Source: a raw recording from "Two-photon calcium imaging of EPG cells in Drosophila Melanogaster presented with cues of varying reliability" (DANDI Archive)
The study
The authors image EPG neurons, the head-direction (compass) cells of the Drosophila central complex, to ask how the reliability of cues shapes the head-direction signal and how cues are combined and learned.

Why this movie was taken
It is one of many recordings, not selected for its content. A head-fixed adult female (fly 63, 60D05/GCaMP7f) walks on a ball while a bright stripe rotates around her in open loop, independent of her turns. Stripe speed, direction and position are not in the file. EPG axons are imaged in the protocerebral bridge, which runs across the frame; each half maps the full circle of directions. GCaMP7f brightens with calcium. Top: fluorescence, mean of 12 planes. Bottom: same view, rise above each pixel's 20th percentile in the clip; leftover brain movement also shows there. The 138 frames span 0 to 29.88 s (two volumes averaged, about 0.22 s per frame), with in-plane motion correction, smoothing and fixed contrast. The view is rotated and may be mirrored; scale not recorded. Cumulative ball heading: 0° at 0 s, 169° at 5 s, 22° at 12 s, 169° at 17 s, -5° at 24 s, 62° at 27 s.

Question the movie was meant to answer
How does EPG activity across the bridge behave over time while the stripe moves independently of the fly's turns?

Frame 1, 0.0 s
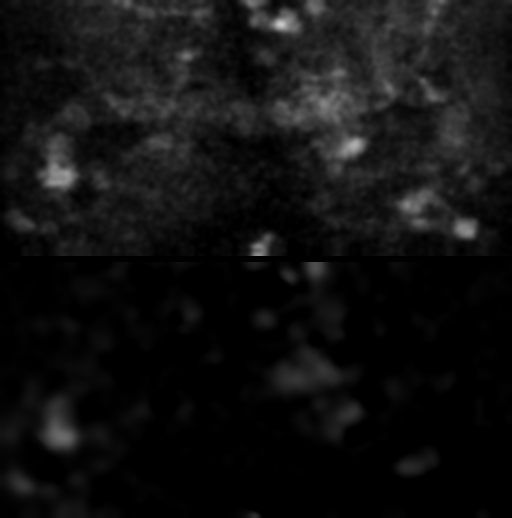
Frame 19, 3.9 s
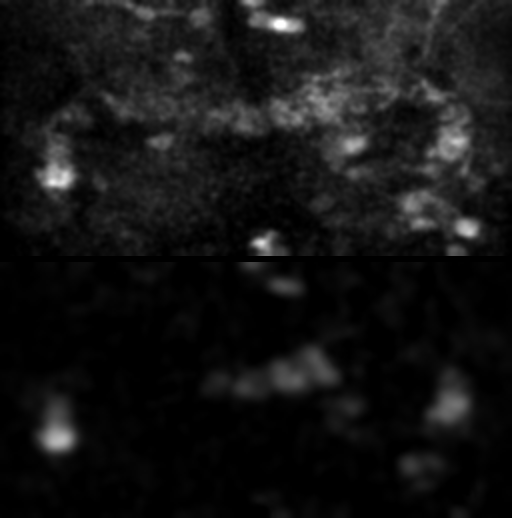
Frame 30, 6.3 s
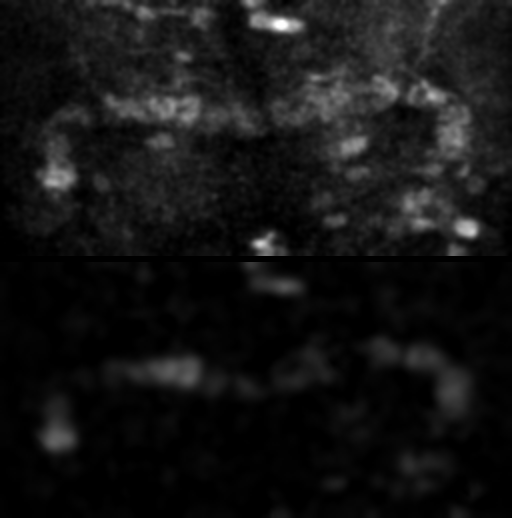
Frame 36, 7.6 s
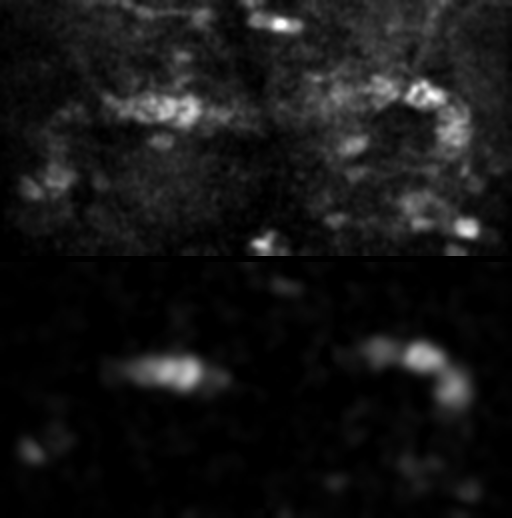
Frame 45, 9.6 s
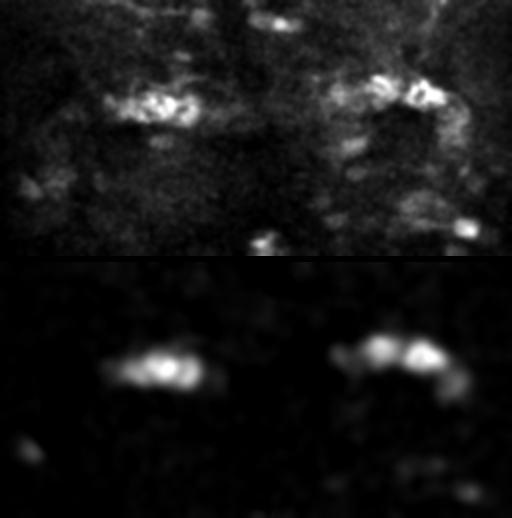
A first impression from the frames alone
The fly's turning direction reverses when the compass bump enters or leaves the seam heading. Background and notes: the ball climbs 0 to 169° (0-5 s), 22 to 169° (12-17 s) and -5 to 62° (24-27 s), and falls between these spans. Frames: EPG axons hold the seam heading during just those rising spans (about 0-5.2, 11.3-16.8 and 23.1-28 s) and the middle/outer-bend side, or a shift from it, during the falling spans. Turn sign is therefore nearly a function of bump position, apart from a small opposite turn at 10-11 s. Inference: the fly may steer relative to the stripe, or the compass may drive steering through central complex output neurons. Turning would then be a result of the heading signal as well as a possible input, which changes how cue weights should be inferred from this 'open loop' trial.

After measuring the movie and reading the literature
Fly turns back and forth with a circling stripe
While a bright stripe circled a fly, apparently once every 12 seconds, the fly turned one way and then the other in each cycle, and both the stripe's timing and the brain's compass signal predicted the turn direction about equally well, so we cannot tell which one steers.

The deciding tests, turning against true stripe azimuth and full-rate yaw against the bump, cannot be run: the files lack stripe position and give heading once a second. What follows is association only, in two movies.

The first reader saw this walking fly turn one way while its compass bump sat at the seam and the other way elsewhere. The coarse pattern is real: 21 of 26 non-zero one-second bins obey it. The tighter claim, reversal as the bump enters or leaves, holds for 1 of 4 transitions; the other 3 miss by a little over 1 s, in both directions, though 1 s sampling could explain part of that.

A stripe clock explains the turning slightly better. The source lists stripe speeds from 30 to 200 deg/s; the bump pattern repeats every 11.56 s, so this is probably a 30 deg/s block with one turn per 12 s. With both rules fitted, a 12 s clock gives the turn sign in 24 of 25 bins and bump phase in 22 of 25; held out, the figures are the same. They disagree on 2 bins, and turning follows the clock in both.

The one other open-loop movie that can be tested points the other way. In rec_15982098 bump phase gives turn sign in 19 of 19 bins (17 held out) and an assumed 6 s clock in 16 (15 held out); all 3 disagreement bins favour the bump. The two movies together do not choose.

The most economical account is that the stripe drives both the bump and ordinary bar-directed steering (about 60%). Flies facing a revolving bar turn against its motion and then with it, reversing near the midline (PMC10115446). That was shown in flight without compass imaging. Sign evidence from the closed-loop movie (r = -0.63) fits if the views share handedness. The main rival is compass-driven steering toward a goal (about 25%), an established mechanism in walking flies (PMC10881393) that fits rec_15982098 well. That turning creates the bump position is unlikely here: the bump circles about twice while heading returns near its start.

Plane averaging, volume pairing and baseline subtraction can distort bump speed and blur timing but cannot make the turning, which is measured on the ball.

The source text I read does not analyse open-loop turning; its Extended Data Fig. 7, which uses such trials, could not be seen. What remains is a caution that such trials can contain turning locked to stripe or bump. It is a new recording of a known kind of behaviour, with the cause untested.

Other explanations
1. The compass drives steering toward a stored goal. About 25%. For: in rec_15982098 the bump rule fits 19 of 19 bins and all 3 disagreement bins, with R2 0.60 at zero lag, above all 26 shifts; goal-versus-heading steering is established (PMC10881393). Against: in the main movie both disagreement bins favour the clock, and 3 of 4 bump transitions miss the turn reversal. Caveat: in rec_15982098 the clock assumes constant 60 deg/s, and bump lock to it is weak and split between both directions (0.44, 0.42), so the stripe itself may not be well described by it.

2. Turning moves the bump into its position. About 5% for the main movie: the bump makes about two one-way revolutions before a final reverse swing in the unwrapped phase while heading returns near its start, and bump velocity does not follow turning (r = 0.18, p 0.37). In rec_15982098 it is not excluded as a contribution, though bump velocity correlates poorly with turning there too (r between -0.28 and 0.11 across lags).

3. Chance alignment of slow signals. About 10%. For: 2.25 cycles; sinusoidal bump fit phase-randomised p 0.13. Against: the 12 s clock, 0 of 300 surrogates.

4. Pure optomotor following: unlikely, since it predicts one turn direction and the sign reverses.

5. Image processing: could not create the turning, which is recorded on the ball. Averaging 12 planes, pairing volumes and the per-pixel baseline could distort bump position and speed along the bridge and blur transition times by about 0.2 s. The 1 s heading excerpt could account for part of the 1 s timing offsets.

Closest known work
PMC10115446 (opened), the nearest. Same: a bar revolves in open loop round a rigidly tethered fly, which steers first against and then with its motion, reversing as it nears the midline. Differs: flight, 90 deg/s, no EPG imaging. It also reports, citing Bahl 2013 (not opened), that tethered walking flies orient to a flickering bar with T4/T5 silenced.

PMC3922833 (opened). Same: position-dependent figure steering, strongest frontally; cites slowly revolving bar work. Differs: flight, no neural imaging.

PMC10881393 (opened). Same: walking fly, bar, EPG heading compared with a goal to drive turning. Differs: bar jumps, not continuous rotation.

PMC12279373 (opened). Steering neurons receive head-direction and direct visual input. No revolving stripe with EPG imaging in the passages read.

PMC10522332 (abstract only). Reversal of optomotor turning under long-lasting rotating stimuli.

PMC7301569 and PMC7688015 could not be opened.

Left as new: only the simultaneous record of turn sign and EPG bump under a rotating stripe, in two movies, without a cause.

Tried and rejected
- My first version treated the stripe clock as clearly better than the bump and left the bump rule unfitted. A fair test cut that back: 24 against 22 of 25 here, and the reverse, 16 against 19 of 19, in rec_15982098. I also counted undersampled movies as testable; they are not.
- Bump velocity against turning velocity: no relation in any open-loop movie (p 0.11 or more); r = -0.63 in closed loop, so the measure works where an effect is expected.
- Lag scans: broad in the main movie, R2 highest near +1 s (0.43-0.44); sharp at 0-0.25 s in rec_15982098 (0.60, 0.57). Calcium delay and 1 s samples prevent a causal reading.
- rec_15982036 gives R2 0.55 at +0.5 s lag, picked from 11 lags in an aliased record with a poor decode (left-right R 0.83); not used either way.
- A joint bump-plus-clock model (R2 0.48) adds little to the clock alone (0.42).
- Cumulative bump phase in the fast movies is unreliable (halves unwrap differently); only their autocorrelation periods are used.

